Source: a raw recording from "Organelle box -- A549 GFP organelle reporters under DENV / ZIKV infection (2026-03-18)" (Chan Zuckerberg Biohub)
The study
Live A549 human lung adenocarcinoma cells, each well carrying one GFP-tagged organelle marker, were imaged in 3D every 6 hours on a spinning-disk confocal, in two uninfected wells, one Dengue-infected and one Zika-infected well per marker. The collection allows organelle appearance to be compared between these conditions.

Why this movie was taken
It is one field of an uninfected control, well B6; nobody chose it for what it shows. Left panel: GFP-tagged RAB11A, a marker for recycling endosomes, as the archive's maximum projection, which may not span the whole cell depth. Right panel: label-free phase of the same field, one plane. There are only 4 frames, at 0, 6, 12 and 18 h after the first; 0.353 µm per pixel. No virus was added to this well. Fluorescence is reduced in size and shown at gamma 0.7 with fixed contrast, so the brightest parts can saturate. Bleaching, drift and focus are not corrected. Cells can move, divide or detach unseen between frames, and fields of one well may overlap.

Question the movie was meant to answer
How do the RAB11A signal and the cells' number, shape and position compare across 18 h without virus?

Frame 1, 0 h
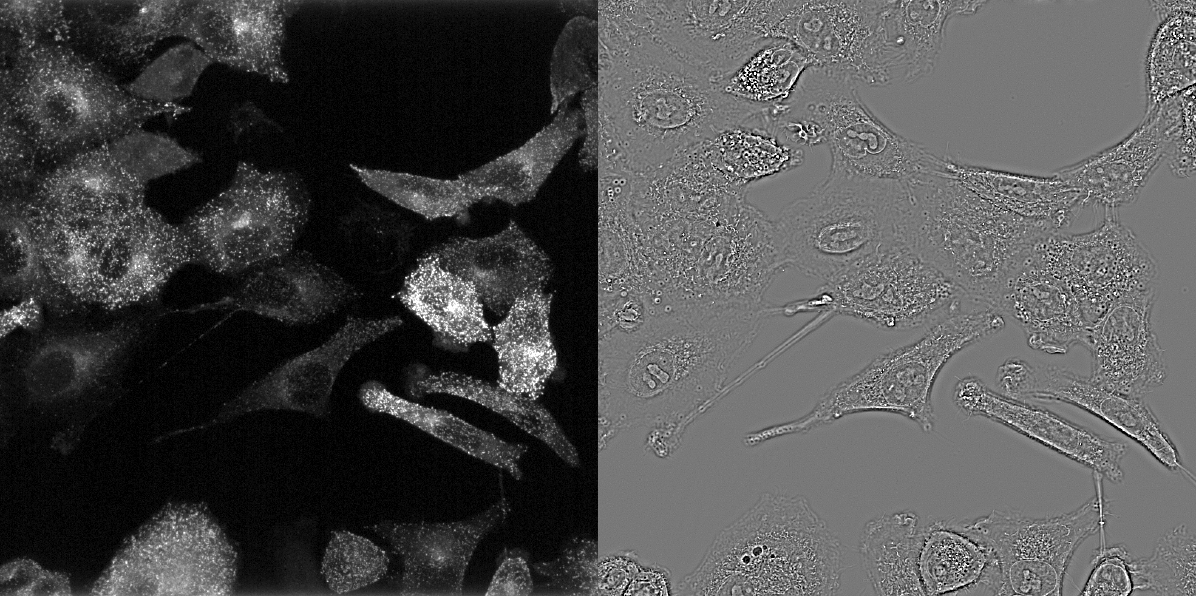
RAB11A is a small GTPase that marks recycling endosomes, the compartment returning internalised receptors and membrane, such as transferrin receptor and integrins, to the cell surface. In other cells, RAB11A vesicles gather around the microtubule-organising centre beside the nucleus, and motors carry them between there and the periphery. This uninfected well shows how far that system and the A549 cells themselves drift over 18 h without virus, the baseline for the Dengue and Zika wells.

At the start, the cells are subconfluent and look viable: broad, flat cells form patches, while spindle-shaped cells border bare substrate, some with long thin processes that may be trailing tails of migrating cells. RAB11A appears as many fine puncta throughout the cytoplasm, and several cells also have a brighter cluster near the nucleus, consistent with a pericentriolar recycling compartment. Signal per cell varies widely: two neighbours are packed with bright puncta, while some well-spread cells seen in phase are nearly dark, probably because tagged-protein expression differs. Two thicker, phase-contrasty cells show mostly diffuse signal, which may mean that their vesicles lie outside the projected depth. No cell is clearly in mitosis. Single time points cannot show vesicle transport or recycling rate.

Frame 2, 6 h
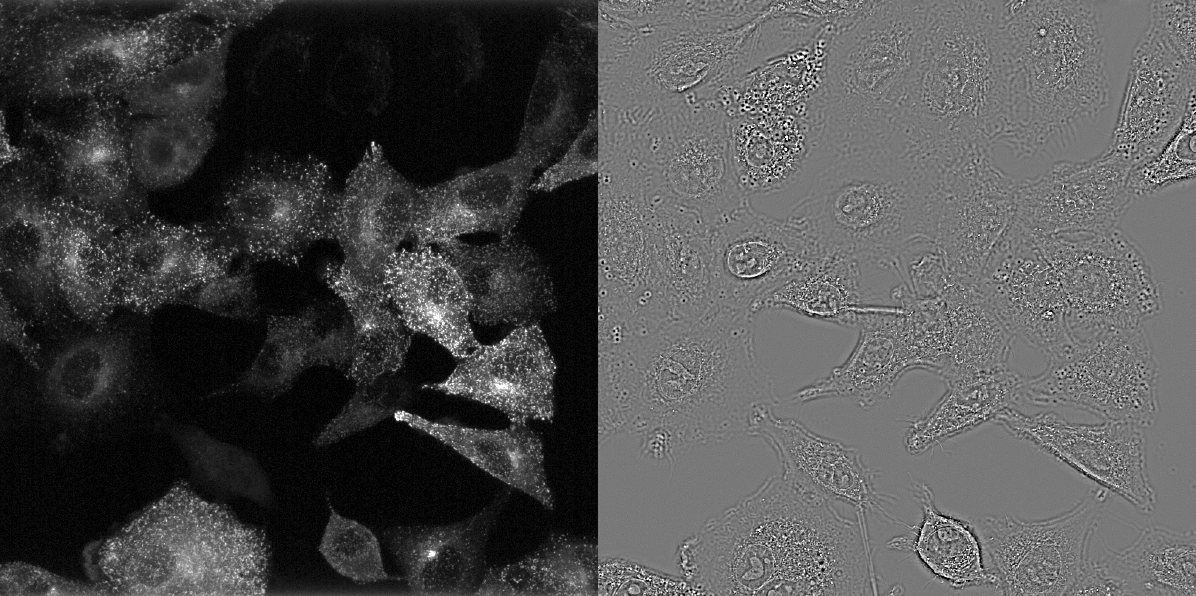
Over six hours the A549 cells have migrated and spread, cutting bare substrate from about 32% to 18% of the field: broad cells with very faint RAB11A now occupy most of the upper gap, and cells crowd together in the middle. The long process in the left-centre is gone, but its bulbous tip still sits where it was, so the cell probably tore free or retracted its tail and left the end stuck to the substrate. A different, nearly dark spindle cell now trails one near the bottom.

The two strongly labelled neighbours stayed together and kept roughly the same total signal while each covered more area; the lower one flattened into a triangle. In both, RAB11A now stands out as a juxtanuclear cluster among dispersed puncta. Spreading probably unmasked the recycling compartment, although vesicles may also have gathered there. One of the former parallel spindle cells, apparently the same individual, now has a broad end opposite a thin, RAB11A-rich tip. If that tip is its tail, vesicles are concentrated at the rear, or simply packed into a narrow space.

The two granular, thick cells have moved into contact. Their RAB11A is still mostly diffuse, though one now shows a faint juxtanuclear spot, so a recycling compartment is not wholly absent or out of range. No division is clearly caught, and local crowding alone cannot establish proliferation.

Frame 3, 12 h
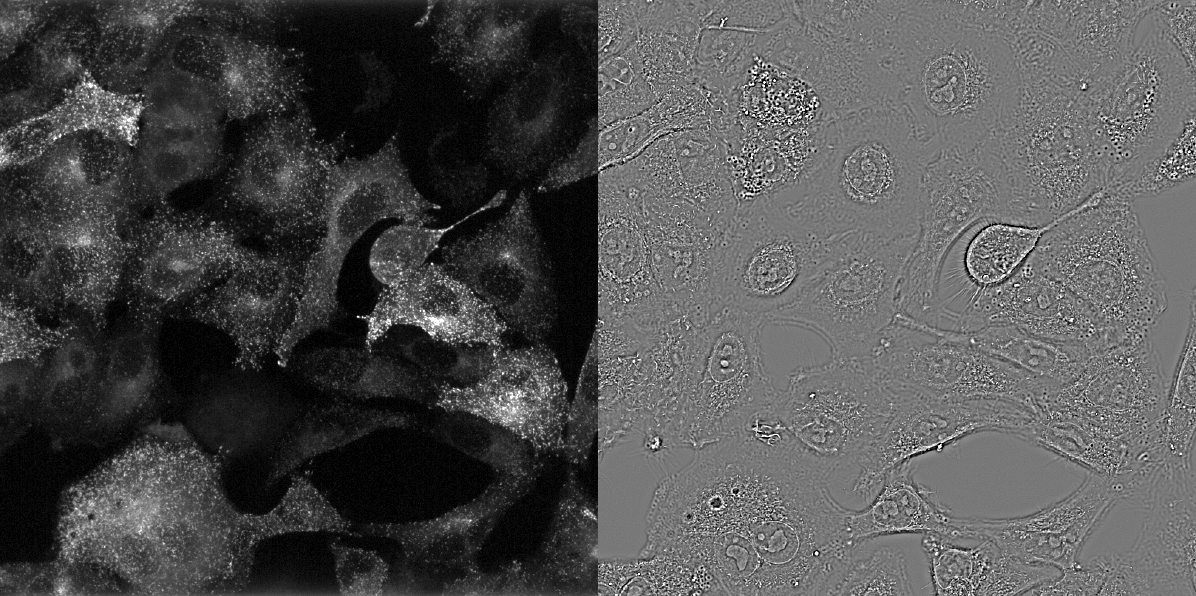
The A549 layer keeps rearranging by migration and spreading, and only about 7% of the substrate is still bare. The dark spindle cell beside the large RAB11A-rich cell has probably moved into the central gap, flattening and losing its tail, while a brightly labelled cell has entered along the left edge. Several separate gaps remain; stretched cells arch around the largest, an oval one, suggesting contractile tension.

A cell beside the strongly labelled pair is now rounded, with fine retraction fibres at one side and a long process at the other. It is probably the moderately labelled cell that lay just beyond the pair at 6 h, because the process reaches back toward that place. It pulled in its edges while its adhesions held, either for detachment or migration, or on entering mitosis. RAB11A outlines its process and fills the body almost evenly. No nuclear outline or metaphase plate is visible, which would fit early mitosis, but rounding also piles vesicles up in projection and could hide a nucleus.

At left, two dim cells lie side by side where one stood, a possible division, though immigration is equally possible. The large RAB11A-rich cell, now further inside the field, clearly holds two nuclei; part of the second was already visible at the field edge at 6 h, so it did not become binucleate in this interval. Elsewhere RAB11A keeps its scattered puncta and juxtanuclear clusters, so the recycling compartment remains organised while cells change shape. The earlier RAB11A-rich tip is no longer identifiable.

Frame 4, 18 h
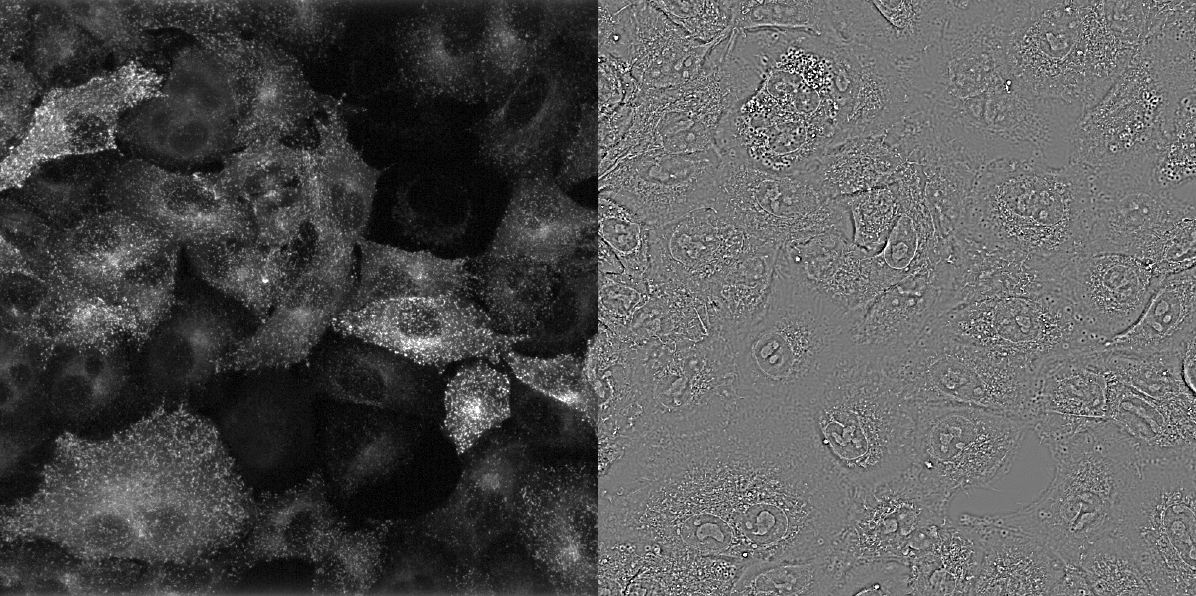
The A549 cells have nearly closed their layer, with only about 1% of the field still bare. Faintly labelled cells spread into the lower oval gap and cut it to roughly a third, leaving a curved remnant, so spreading outweighed any tension holding its rim open. Where the lower member of the RAB11A-rich pair sat, there are now two smaller, similarly bright cells, one compact and one elongated, each with a brighter RAB11A cluster. Together they roughly match that cell's area (about 900 square micrometres) and total RAB11A signal at 12 h, as expected if one cell divided and shared out its marker, each daughter re-forming a recycling compartment. Mitosis itself was missed, and one may still have entered from the edge.

The upper member is now spindle-shaped, its puncta still concentrated beside the nucleus. The rounded cell is gone; it may have respread as the moderately labelled cell above the pair, divided or moved into the crowded centre, and nothing shows that it died.

The two granular cells now share one compact outline with about three nuclei and no visible boundary, so they may have fused, overlapped or divided; their RAB11A remains diffuse. The large RAB11A-rich cell is still binucleate. Over 18 h without virus, cell shape and neighbours therefore changed much more than RAB11A's punctate, juxtanuclear organisation, so crowding or a single bright cluster is not by itself evidence of infection.

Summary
RAB11A helps return internalised receptors and membrane to the cell surface. In A549 cells without virus, the marker shows scattered puncta and, in many cells, a juxtanuclear cluster, probably the recycling compartment near the microtubule-organising centre. Recycling of integrins through RAB11-positive endosomes supports adhesion and migration in other cells [PMC5824891], but these frames show compartment position, not traffic.

At 0 h the cells are subconfluent, and spindle-shaped cells border bare substrate. By 6 h broad, faintly labelled cells occupy most of the upper gap. One of the two strongly labelled neighbours has flattened, and both show a clear cluster. At 12 h several gaps remain, cells arch around the largest, and one cell has rounded up while its retraction fibres and a long process remain. By 18 h that gap has shrunk to about a third, the others have closed, and the rounded cell is no longer identifiable. Two smaller bright cells lie where the lower neighbour sat. They are probably its daughters, since together they roughly match its area and RAB11A signal. Migration and spreading, probably with some division, fill the layer, while puncta and clusters persist in most labelled cells.

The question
The movie answers this partly. RAB11A keeps its overall pattern of puncta with juxtanuclear clusters from 0 to 18 h, and brightness varies more between cells than over time. The cells change much more: bare substrate falls from about 32% of the field to 18%, 7% and 1%, while many cells switch between spindle, flat and compact shapes. Two other uninfected fields, one from each control well, closed in the same way, from about 25% to under 1%. Nuclei counted by eye rise from about 30 to just over 50, so the field does hold more cells at the end, but division and immigration cannot be separated across 6 h gaps. Few individuals can be followed throughout. Total signal cannot be compared reliably, because cells enter and leave, bleaching is uncorrected, the brightest cells partly saturate at 0 h and the projection may miss depth. Uninfected fields alone cannot show a viral effect.

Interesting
1. The large RAB11A-rich cell has two nuclei at 12 and 18 h, and part of the second is already in view at 6 h, so it was binucleate before then. It may have failed cytokinesis, since blocking RAB11 binding by its effector FIP3 raises binucleate cells in HeLa [PMC3310825], or fused with a neighbour; marker expression could also contribute. Another uninfected well has a RAB11A-labelled cell with about three nuclei, so such cells do not need virus. I am confident of the two nuclei, but not of the cause. Nuclear and membrane labels with frequent imaging, compared with untagged cells, would test this.

2. Two thick, granular cells show mostly diffuse RAB11A throughout, meet by 6 h and share one outline with about three nuclei at 18 h. Their granules could be lipid droplets, which A549 cells do form in culture [PMC5085087], or vacuoles. RAB11A may be more cytosolic there, or its vesicles may be out of range, though one cell had a faint juxtanuclear spot at 6 h. The association is clear in these cells, its cause uncertain. Full-depth stacks with lipid, lysosome and membrane dyes would separate these and test for fusion.

3. A spindle cell has a RAB11A-bright tip at 6 h, and a probable earlier view of it has a bright end at 0 h. Vesicles may gather at one pole, or the tip may just be thick. Confidence is low. Minute-scale imaging with a volume marker and integrin label would show polarity and cargo.

